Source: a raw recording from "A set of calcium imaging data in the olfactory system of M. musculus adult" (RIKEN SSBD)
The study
In vivo two-photon GCaMP imaging of the adult mouse olfactory system, comparing activity under different nasal airflow conditions and during odors at several dilutions.

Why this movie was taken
It is one of a series of mixture and dilution trials under periodic or continuous airflow. It shows olfactory bulb mitral/tufted cells (dendrites in glomeruli, inferred); GCaMP variant not recorded. Odor: valeraldehyde + amyl acetate 1:100000, proportions unknown (from the file label). Airflow: periodic, one artificial sniff per 0.6 s (inferred). Both panels show the same 509 x 24 µm strip, 0.66 µm per pixel, enlarged 3x. Top: fluorescence (gray, lightly smoothed). Bottom: dF/F against the 41-46 s mean, 4 µm blur: black no change, red +30%, yellow +80%, white +150% or more, blue -25%, cyan -50%. The 188 frames, 0.106 s apart, each average 3 scans and cover 41.0-60.8 s of a 315 s recording. Stimulus and breathing traces are absent; the first of six odor presentations is put at about 48 s, inferred from sampled trials of the series. No motion or bleaching correction. The excerpt was not chosen for its content and may be uneventful.

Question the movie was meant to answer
Does fluorescence in this strip change around the odor presentation or with the sniff cycle under periodic airflow, and if so where and when?

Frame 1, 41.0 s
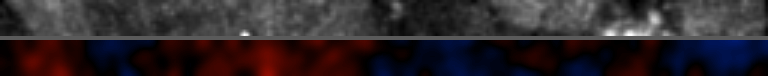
The strip crosses the surface of a living mouse's olfactory bulb, where mitral and tufted cells probably spread their dendritic tufts inside glomeruli. Each glomerulus collects axons from sensory neurons carrying one type of odorant receptor. Their glutamate depolarizes the tufts, calcium enters, and GCaMP brightens, while local inhibitory interneurons restrain and time the output. In other work, sensory neurons also respond to the mechanical force of airflow, so pulsed air alone can pace glomeruli. Here an artificial sniff about every 0.6 s should supply that rhythm, and the dilute valeraldehyde and amyl acetate mixture, expected near 48 s, will test how odor input adds to it or suppresses it.

For now the bulb is in its pre-odor state. Broad patches of finely textured neuropil, probably glomerular dendrites, are separated by darker gaps that may be vessels or glomerular borders, and the few compact bright structures could be cell bodies or dense processes. Calcium is modestly above its baseline mean in the neuropil of one half, and slightly below it in several other patches, most broadly at the far end. These differences could reflect glomeruli at different sniff phases or spontaneous firing, but one frame cannot separate these from noise or slight brain movement.

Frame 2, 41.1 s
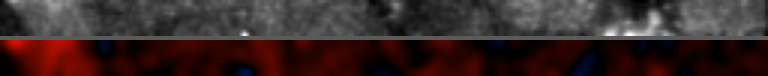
The glomerular neuropil at the end away from the compact bright structures gains calcium within about 0.1 s, roughly doubling its rise to about 15% above baseline across most of that patch. At the opposite end, the neuropil that was slightly below its mean is now just above it, so its low state was brief rather than a lasting difference between glomeruli. The mid-strip patch that was strongest before has barely changed.

A rise this fast and broad would fit many dendrites of one glomerulus depolarizing together, probably because an artificial sniff drove their sensory axons mechanically, with neighbouring glomeruli following more weakly or at another phase. No odor is expected yet. Slight brain movement remains a rival, since the bright structures also change shape a little, and a pulse-driven response should recur in the same patch about every 0.6 s.

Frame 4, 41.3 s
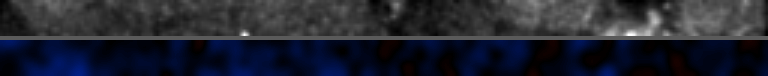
The whole strip drops to a low-calcium state within about 0.2 s. The end patch that had just peaked falls first to a weak rise and then to roughly 10% below its mean. Midway, the neuropil between mid-strip and the compact bright structures, and the glomerular patch beyond them, were still modestly raised, but 0.1 s later nearly all the neuropil is slightly below baseline.

If an artificial sniff drove the rise, this would be the trough between pulses: sensory axons stop releasing glutamate, inhibition from periglomerular and granule cells probably curbs mitral/tufted firing, and calcium is pumped out. The staggered decline could mean glomeruli peak at different sniff phases, but these differences are small.

The speed weakens that reading, because GCaMP usually takes a few hundred milliseconds to dim, and a nearly strip-wide fall could also come from a slight focus shift. A sniff-driven patch should rise again near 41.7 s.

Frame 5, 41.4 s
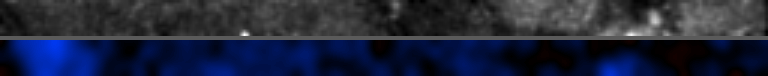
The glomerular neuropil at the end away from the compact bright structures keeps losing calcium, from 5-10% below its mean to nearly 20% below within 0.1 s. The deepest loss spans about 40-50 µm, small for a single glomerulus but plausible for one cut off-centre, while the middle of the strip dips only slightly and the neuropil beyond the bright structures stays close to baseline.

This uneven fall argues against the uniform focus shift I raised earlier and fits one glomerulus whose tufts swing more strongly than their neighbours'. Peak to this low took about 0.3 s, half the expected sniff cycle, so its dendrites are probably between pulses, with little glutamate arriving and calcium being cleared. Stronger inhibition could deepen the trough, but the movie does not show it.

Local tissue movement is still possible, because the bright structures change outline and a small spot beside them dims too. One swing does not establish a rhythm.

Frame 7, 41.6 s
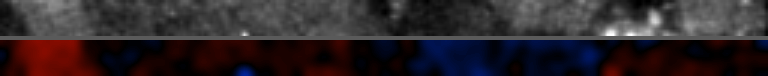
The end glomerulus recovers from its trough and gains calcium a second time. Its neuropil lifts only partly at 41.5 s, then jumps within about 0.1 s from roughly 10% below its mean to about 15% above it, across the same 40-50 µm patch that peaked at 41.1 s. This return, about 0.5 s after the first high and close to the time predicted, supports sniff pacing: a new air pulse probably makes the sensory axons release glutamate together, depolarizing many tufts at once.

The neuropil from there to mid-strip rises only weakly, while that between mid-strip and the compact bright structures stays about 5% below its mean. Those neighbours may receive weaker drive, later drive or more inhibition. This contrast again argues against a uniform focus shift. Movement tied to the mouse's own breathing or to the air pulse is still possible, since a small spot at the strip's edge dims as the bright structures brighten. Two rises suggest a rhythm but do not prove one.

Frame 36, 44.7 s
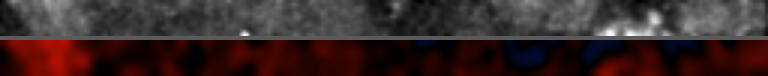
The end glomerulus is still pulsing at about the expected artificial sniff interval, with no clear sign of odor yet. Its neuropil peaks near 44.1 s and again at 44.7 s, swinging from roughly 17-19% below its mean to 16-18% above, much as it did three seconds earlier. It loses calcium over about 0.3 s but regains most of it in 0.1 s. That asymmetry would fit sensory axons releasing glutamate in a burst, followed by slower clearance, although 0.1 s sampling is too coarse to rule out smooth tissue sway.

The neuropil beyond mid-strip follows more weakly and about 0.1 s later: it is still low when the end glomerulus has risen, and the far end stays slightly raised after that glomerulus has fallen. Differences in receptor sensitivity, airflow reaching the epithelium or local inhibition could cause the lag. The small edge spot that dimmed at 41.6 s stays steady through this last rise, but the compact bright structures also pulse, so a little sniff-locked movement remains possible.

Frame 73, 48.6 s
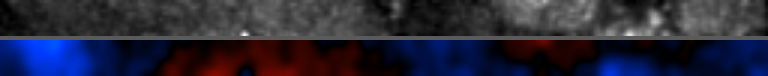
The end glomerulus keeps pulsing about every 0.6 s and shows no odor response of its own, although the inferred odor onset has just passed. Its neuropil is about 17% below its mean near 48.0 s, reaches about 12% above by 48.3 s, then falls to about 22% below at 48.6 s. The peak is no higher than before and the trough perhaps slightly deeper, so the sniff drive probably still dominates there.

The neighbours' timing is more distinct. A dim patch of neuropil past mid-strip rises nearly 10% at 48.3 s and holds through 48.4 s as the end glomerulus fades, stopping sharply at the next glomerulus. That border suggests separately driven dendrites better than shared movement. At 48.6 s, the broad mid-strip neuropil rises about 6%, up to 10% in places, while the end glomerulus is in its trough; at the trough 0.6 s earlier it was about 7% below its mean. This departure could be the first odor input or a shifted sniff response, but it appears in only one frame and needs to recur.

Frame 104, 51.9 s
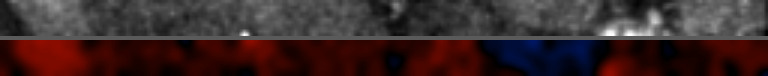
The odor mixture excites two neighbouring glomerular territories strongly, then the bulb returns to its sniff rhythm. Soon after the inferred onset, the mid-strip neuropil surges within about 0.1 s from +6% to nearly 60% at 48.7 s, reaching 70% in places, across about 130 µm, so it is one large glomerulus or several adjoining ones. The dim patch past it, about 55 µm wide, reaches 50% roughly 0.2 s later. Both fall back and surge again near 49.4 and 49.6 s, then only to 20-25% by 50.0-50.1 s. Their sensory neurons probably bind one of the odorants, and glutamate arrives in a burst on each pulse. The third response could be weaker because odor is leaving, receptors adapt or inhibition builds. The bright structures and far end rise only 10-15%.

The end glomerulus does the reverse. Its peaks shrink to 5-7% near 48.9 and 49.5 s while its troughs persist, then regain about 19% by 51.3 s. Lateral inhibition from the excited neighbours could do this, as could altered airflow during odor delivery. By 51.9 s every patch is back in its sniff-paced range.

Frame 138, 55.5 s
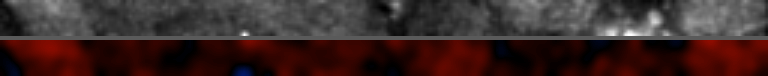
About 7.5 s after the inferred odor onset, the bulb shows only the sniff rhythm, so the odor response has not outlasted its few cycles. The mid-strip territory and the dim patch past it, which surged with odor, now swing by less than about 10%, as they did before it, with no clear rebound or lasting suppression. The end glomerulus falls from about 17% above its mean at 54.9 s to 19% below at 55.2 s, then returns to about +13% by 55.4 s. That amplitude matches the pre-odor cycles, so its mitral/tufted dendrites have recovered their full sniff drive.

The order among glomeruli also persists. Mid-strip neuropil regains baseline by 55.3 s, before the end glomerulus, while the dim patch past mid-strip and the far end rise most strongly only at 55.5 s. Stable lags probably reflect differences in sensory input timing or local inhibition. The glomerulus before the bright structures stays nearly flat, even as most others dip, so the sniff barely drives it.

The small edge spot dims at both peaks of the end glomerulus, so cycle-locked tissue movement may contribute locally.

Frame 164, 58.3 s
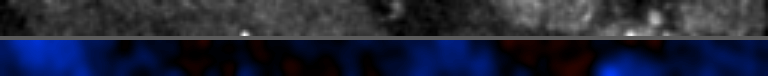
About 10 s after the inferred odor onset, the bulb is still paced by the sniffs, and the end glomerulus shows no lasting change. Its calcium climbs from about 20% below its mean at 57.6 s to almost 20% above by 57.9 s, then falls back to about 15% below by 58.2-58.3 s, so sensory input probably still arrives as a burst on each air pulse. This rise takes about 0.2 s, passing through baseline, so the sharp asymmetry at 44.7 s was partly a matter of when frames fell in the cycle.

Mid-strip neuropil again leads, nearing baseline at 58.3 s while the end glomerulus is still low. The dim patch past mid-strip barely reaches baseline this cycle, well short of 55.5 s, suggesting variable drive or inhibition; so long after its odor response, one weak cycle is poor evidence for delayed suppression. The glomerulus before the bright structures stays within a few percent of baseline through the whole cycle, so any opposite phase is too weak to read from one sniff.

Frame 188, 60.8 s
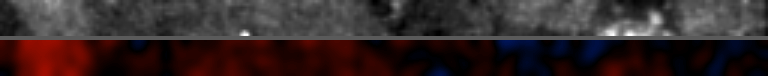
The sniff rhythm carries through to the end of the excerpt, and about 13 s after the inferred onset the brief odor response has left no lasting mark. The end glomerulus goes from about 14% above its mean at 60.3 s to 18% below at 60.6 s and back to about +16% at 60.8 s. The peaks I noted since 41.1 s fall close to multiples of 0.6 s, so an external airflow pulse probably drives them more than free-running breathing or spontaneous firing.

The neighbours keep their order: mid-strip neuropil rises first at 60.7 s, and the far end peaks last at 60.4 s. The dim patch past mid-strip recovers to about +5% at 60.3 s, making lasting odor suppression unlikely. The glomerulus before the bright structures rises about 4% in the trough; a swing this small could be weak lateral inhibition, local movement or noise.

The edge spot now dims in the trough, so its dimming is not confined to peaks as 55.5 s suggested; local movement still cannot be excluded.

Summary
In the olfactory bulb, sensory axons release glutamate onto mitral/tufted dendrites in glomeruli; calcium enters, GCaMP brightens, and local interneurons limit the response. Here one patch about 45 µm wide at the end of the strip, probably one glomerulus, pulsed every 0.60 s from 41.1 s to 60.8 s, usually from about 19% below its mean to 16% above. Air pulses probably drove this mechanically: odor-free airflow is thought to activate sensory neurons partly through mechanosensation [PMC7378796]. Neighbours pulsed more weakly: mid-strip neuropil slightly led, while the patch past it and the far end lagged.

The odor then excited different glomeruli. From 48.7 s the mid-strip territory, about 130 µm wide, reached 50-60% in two successive pulses and about 20% in a third at 50.0 s. The patch past it reached 50% in its first two pulses, about 0.2 s later each time. During the first two, the end glomerulus peaked at only 5-7%. By 51.3 s all were back in the sniff rhythm.

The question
Yes to both. Fluorescence follows the sniff interval throughout, most strongly in the end glomerulus (compare 41.4 s with 44.7 and 60.8 s). In two companion trials with continuous airflow that glomerulus had no 0.6 s rhythm, so pulsed airflow is the likely pacemaker, although no airflow trace confirms phase-locking.

Around the odor, the mid-strip territory and the patch past it brightened strongly between about 48.7 and 50.2 s. The same two regions responded at nearly the same time in both companion trials, which makes odor the likely cause despite the inferred onset. The glomerulus before the compact bright structures hardly responded, and no patch kept a lasting rise or clear suppression.

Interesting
1. The glomerulus that follows air pulses most strongly is not excited by odor, and its peaks shrink for two cycles while its neighbours surge. Strong lateral inhibition is reported to be sparse among glomeruli [PMC6367436], so this pair could be a connected exception, but altered airflow during odor delivery could do the same. The weakening is fairly certain; its cause is not. Compare all six presentations with blank-valve trials, recording airflow, then block GABA receptors.

2. The mid-strip response leads the patch past it, and odor peaks there come about 0.1 s earlier in the sniff cycle than its own odor-free peaks. Receptor affinity or odor transport in the nose may set this. In both continuous-airflow trials the response still came as two pulses, so the odor itself was probably pulsed. I am moderately confident, because 0.106 s sampling is coarse. Faster scans of sensory axons and dendrites, with the odor pulse recorded, would locate the delay.

3. Sniff-locked movement may add to the small signals. The edge spot and bright structures vary at the sniff interval only under periodic airflow, with apparent shifts of about 0.2 µm. The weak opposite swing before the bright structures, about 2% and only in part of it, could arise this way. The odor surge is far too large and sharply bounded for such a shift. A calcium-insensitive second label would measure movement.

